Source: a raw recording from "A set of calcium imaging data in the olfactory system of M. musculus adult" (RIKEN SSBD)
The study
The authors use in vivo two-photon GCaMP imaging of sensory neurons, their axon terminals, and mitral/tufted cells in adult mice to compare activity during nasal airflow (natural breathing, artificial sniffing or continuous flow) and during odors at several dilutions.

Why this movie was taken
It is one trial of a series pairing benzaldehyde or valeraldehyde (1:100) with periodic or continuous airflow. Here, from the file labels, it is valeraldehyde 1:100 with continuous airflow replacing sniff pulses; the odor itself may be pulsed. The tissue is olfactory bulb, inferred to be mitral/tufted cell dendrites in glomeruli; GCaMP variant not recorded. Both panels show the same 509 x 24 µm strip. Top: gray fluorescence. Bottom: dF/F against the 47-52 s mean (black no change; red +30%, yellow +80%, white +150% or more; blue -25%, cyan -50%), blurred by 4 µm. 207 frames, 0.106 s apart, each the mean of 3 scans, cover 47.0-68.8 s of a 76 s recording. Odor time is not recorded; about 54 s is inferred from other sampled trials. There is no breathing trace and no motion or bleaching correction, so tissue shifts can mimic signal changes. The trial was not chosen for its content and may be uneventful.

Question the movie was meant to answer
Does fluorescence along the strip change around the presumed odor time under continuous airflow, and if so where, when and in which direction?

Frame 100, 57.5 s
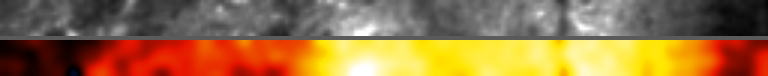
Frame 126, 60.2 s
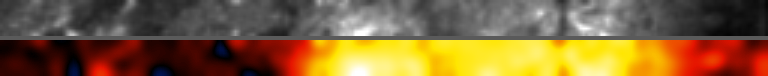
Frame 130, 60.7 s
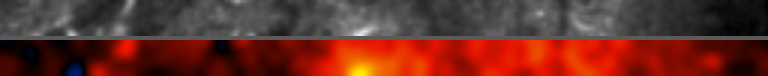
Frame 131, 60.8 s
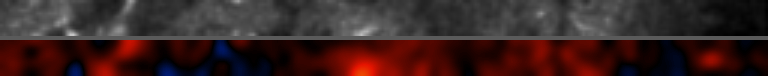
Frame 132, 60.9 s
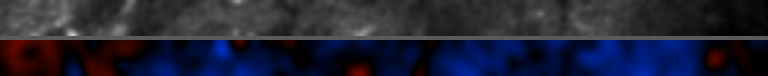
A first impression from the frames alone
The calcium floor between bouts falls steadily while bout peaks barely decline. Seen: in frames about 0.2 s after successive peaks, central tuft signal is lower each time: very high at 55.7 s, somewhat lower at 56.3 s, lower at 57.6 and 59.4 s, and lowest at 60.0 s. The noted peaks fall only modestly (about +105-145% early, +95-115% for the last). Inference: a tonic component adapts, or inhibition builds, while the pulsed component survives, so each pulse stands out more. The later undershoot may be this falling floor, unmasked when the pulses stop, and not a process that starts at offset. The notes describe fast troughs and a later dip without linking them.

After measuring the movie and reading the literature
Odor pulse responses adapt; peaks fall like troughs
During ten rapid odor pulses, the calcium signal in three regions of a mouse olfactory bulb slowly falls by about the same amount at its peaks as at its troughs, which looks like ordinary adaptation; these data cannot show whether the fall causes the dip after the odor ends.

The decisive tests are missing or unfavourable: separating an adapting tonic part from surviving pulses needs the indicator's ceiling, and linking it to the undershoot needs true deconvolution of the 28 Hz scans.

What is seen: ten calcium transients, 0.60 s apart, ride on a plateau during valeraldehyde. No such rhythm precedes odor here, though it does in the periodic-airflow trials, so pulsed odor is the likely but unrecorded driver. Troughs sink in 3 of 3 main regions. Peaks sink too: C -0.37 against trough -0.40; D -0.35 against -0.50; E -0.37 against -0.25. Across six movies the two agree within 2 SE in 14 of 18 region-trials, and the trough falls more by 2 SE in only 1 of 18. The first reader's contrast mainly reflects percentages of a low and a high value, plus stills at drifting pulse phases. Region B, next door, loses peak and trough in proportion (50% and 56%).

What it means: on the raw scale an additive decline fits main C-E better than linear shrinkage. However, assuming an indicator ceiling of 1.5 times the peak reverses this in all three. The claim that the pulsed component survives is therefore undecided.

The undershoot does not simply continue the slow slope: the main regions drop a further 1.18-1.30, 90% of it within 1.16 s of the last trough. But in-train troughs are truncated decays; in C and D the last fall copies earlier ones for 0.3 s before continuing. Deconvolution with an assumed constant suggests suppressed drive between pulses in some cases, strongest in benzaldehyde, but in main C-E above the post-odor level. Benzaldehyde E shows little extra drop (0.38-0.41). So partial unmasking is neither shown nor excluded.

Central regions decline about half as much to continuous-flow benzaldehyde, with only slightly shallower undershoots. I do not build on this: E undershoots and periodic-flow C undershoots do differ between odors, and the quiet undershoot (residual 0.007-0.011 against 0.022-0.031 at baseline) may be a floor of silence, though not display clipping.

Frame averaging blunts peaks and troughs and could bias amplitudes, but would not create a seconds-long decline. Lateral motion was nil in sampled frames; falling odor delivery cannot be excluded.

Adaptation across repeated odor sampling, varying with odor and glomerulus, is known (PMC8059884), with postsynaptic circuits contributing (PMC8578712). The source paper was not accessible. All trials appear to show one field and two odors, so no wider claim is made. The finding is best filed as ordinary adaptation.

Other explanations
1. Additive tonic loss with intact pulses, running into the undershoot (reader): about 10%. For: raw-scale fits; falling inferred troughs in C and D. Against: saturation test; step after last pulse; region B shrinks proportionally.
2. Proportional adaptation compressed at the peaks by indicator saturation: at least as good as the additive form; this is one form of the best explanation, not excluded by anything here.
3. Undershoot limited by a floor of silence: plausible. Residual variation in the undershoot is 0.007-0.011 against 0.022-0.031 at baseline in main C-E, and sniff modulation weakens there in the periodic trials. Not display clipping: no gray pixel near black, none cyan-clipped. A floor makes comparison of undershoot depth between odors uninformative.
4. Falling odor concentration in later pulses: possible, delivery not recorded.
5. Indicator decay alone: keeps troughs high, but fixed pulses would give a steady floor.
6. Lateral motion, bleaching, display: unlikely, under 5%. Sampled frames show 0.0 um shift; region A does not fall below its own baseline level during the train. Slow focus change was not separately measured.

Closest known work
Nearest, opened at passages: PMC8059884. Glutamate onto mitral/tufted dendrites across repeated inhalations adapts, facilitates or is suppressed depending on odor, concentration and glomerulus, with tonic and inhalation-linked signals; calcium in the same glomeruli follows it (r=0.87-0.90). Same: slow, odor-dependent adaptation under a fast rhythm. Differs: inhalation-driven, not apparently odor-pulse-driven; passages read do not compare trough with peak decline. Left as new: only that comparison, in one field.
PMC8578712 (opened at passages): blocking postsynaptic glutamate receptors reduces adaptation across inhalations. Same slow process, different signal.
PMC4585128 (abstract a check, passages): habituation of mitral/tufted glomerular responses after 30 s odor, attributed to reduced peripheral input; longer time scale.
PMC3610170 and PMC6597857, opened at passages: sniff-linked dynamics, no matching trough analysis there.
PMC8369031 (not opened): review of adaptation.

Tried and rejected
Rejected: 'peaks barely decline'; a steady fall. Dropped from my first draft after testing: that the additive form is established (reversed by saturation inversion), and that the undershoot is independent of odor (contradicted in E and in periodic C; possible floor). Decline against undershoot: r=0.37 over 17 non-independent region-trials (Val55 D left out), inconclusive.
Against the 'large step' reading: in Bz48 and Bz49 E the drop after the last trough is only 0.41 and 0.38, no larger than about the decline itself.
Limits: 0.106 s frames, each a mean of 3 scans, blunt peaks and troughs and sample a different phase each cycle, which can mislead selected stills; the phase-locked fit handles the phase drift but not the blunting. Full 28 Hz scans, indicator calibration, odor record and inhibition blockade are not available. Deconvolution is a first-order filter with an assumed constant.

